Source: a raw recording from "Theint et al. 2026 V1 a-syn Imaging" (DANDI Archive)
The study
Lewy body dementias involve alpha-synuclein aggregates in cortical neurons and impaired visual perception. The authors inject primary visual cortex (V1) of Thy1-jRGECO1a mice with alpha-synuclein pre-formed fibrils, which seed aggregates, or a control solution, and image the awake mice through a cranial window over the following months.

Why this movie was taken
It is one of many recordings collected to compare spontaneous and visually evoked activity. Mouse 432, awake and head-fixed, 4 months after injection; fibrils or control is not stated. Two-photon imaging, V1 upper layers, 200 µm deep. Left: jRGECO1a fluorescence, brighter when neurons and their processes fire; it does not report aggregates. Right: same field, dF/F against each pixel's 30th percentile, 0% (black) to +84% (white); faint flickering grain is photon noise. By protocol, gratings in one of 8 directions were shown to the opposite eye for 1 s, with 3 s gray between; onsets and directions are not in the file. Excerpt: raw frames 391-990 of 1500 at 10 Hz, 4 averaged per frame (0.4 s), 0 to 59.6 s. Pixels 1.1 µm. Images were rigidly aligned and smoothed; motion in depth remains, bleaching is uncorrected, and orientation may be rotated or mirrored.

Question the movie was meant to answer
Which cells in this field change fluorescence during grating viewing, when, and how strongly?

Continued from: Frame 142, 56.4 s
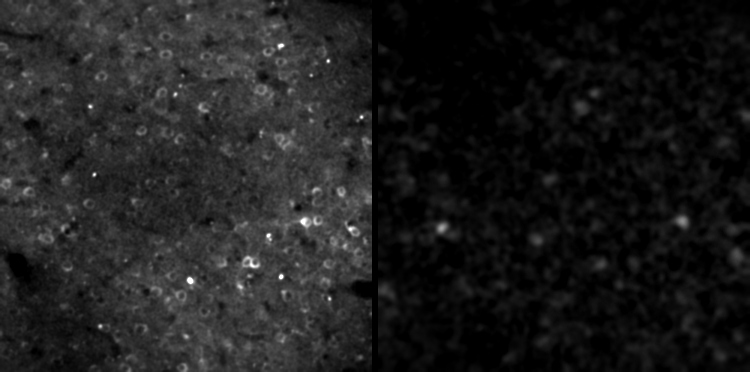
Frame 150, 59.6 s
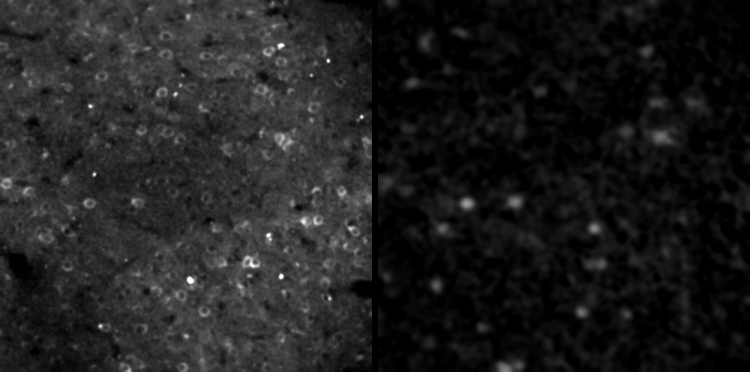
Pyramidal cells go through another quiet-then-active round. The soma beside the probable vessel fades within one step at 56.8 s, as fast calcium clearance allows, while the distant ring of 56.4 s is still bright and fades only at 57.2 s, which supports real firing there.

At 57.2 s three other somata fire strongly: one of a touching pair, the one beside the probable lysosomal speck, and one at the edge. The first last fired this strongly at 25.2 s, 32 s before, so tuned responses in a repeating order of directions hold to the end.

Neuropil collapses by 57.6 s, right after this group, and returns unevenly, on one side first at 58.4 s. During the low, at 58.0 s, an edge cell and a soma near the large probable vessel brighten strongly, the latter with its raw ring, so both probably fired.

One soma in a tight cluster leads at 58.8 s together with the upper central repeater and weakens by 59.6 s, when several scattered cells are active. Two central rings brighten together in place, supporting new spiking.

One set of cells thus fires at a fixed point of each cycle, with the members changing from cycle to cycle and repeating after eight. That is the signature of direction-tuned grating responses. Much of the rest is probably spontaneous or state-driven, and no effect of fibrils can be assessed.

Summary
Excitatory neurons in upper V1, probably layer 2/3 pyramidal cells, fire here in sparse, changing sets. Spikes admit calcium, jRGECO1a brightens, and the signal usually fades within about a second. Two kinds of activity interleave.

One is locked to a cycle of exactly 4.0 s, the trial length. About 1.2 to 1.6 s into each cycle counted from the start of the clip (1.2, 5.2, 9.2 s and so on to 57.2 s), a group of somata rises for about a second. One soma takes part in all 15 cycles, at roughly 20 to 80% dF/F. Other members change from cycle to cycle and return after eight: the cells of 1.2 s fire again at 33.2 s, those of 9.2 s at 41.2 s, and the 25.2 s cell at 57.2 s.

The other is not tied to that 32-s sequence. An upper central soma leads at 12.4, 16.0, 20.0, 23.6, 28.0 and 47.6 s, usually just before the locked group, and further cells fire at 8.4, 11.2, 30.4 and 42.4 s.

Neuropil dips in every cycle directly after the locked group, most deeply around 6.8, 14.8, 26.4, 35.2 and 50.4 s. Resting outlines stay in place then, so the dips are probably real quieting. Movement is evident instead at about 9.6-10.0 s and 29.2-33.6 s.

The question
The movie answers this in good part, although onsets and directions are missing. Of 102 active sites followed, 34 fired in the locked window, and in 23 of these the pattern across cycles repeated eight cycles later. Eight directions at 4 s each make a 32-s sequence, so these are very probably direction-tuned responses to gratings shown in fixed order. Two other recordings from this dataset show the same 32-s repeat. Peak responses mostly reach 25 to 80% dF/F, and the strongest meet the +84% display limit, so their true peaks may be higher.

The exact onset, the preferred directions and the split between onset and offset responses cannot be read. Firing outside the window is mostly spontaneous or state-driven, as far as this movie shows. Fibril effects cannot be assessed.

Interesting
1. Locked cells repeat after eight trials, whereas cells active about a second earlier mostly do not. This suggests tuned grating responses on a background of spontaneous firing. I am confident of the repeat, fairly confident of the cause. The stimulus log, or a shuffled order of directions, would test it.

2. Neuropil falls by about 5% just after the locked cells fire. Gratings may drive a few cells while suppressing the rest, or arousal may change on each trial. I am confident of the timing, not the mechanism. Varying grating duration and contrast, with pupil and running records, would separate them.

3. Nearly all the repeating cells, 22 of 23, lie in one half of the field, although fewer than half of the active sites do. Their receptive fields may fall on the stimulus, or responsiveness may be uneven across this patch of cortex. Mapping receptive fields and, later, aggregates in the same tissue would show which.

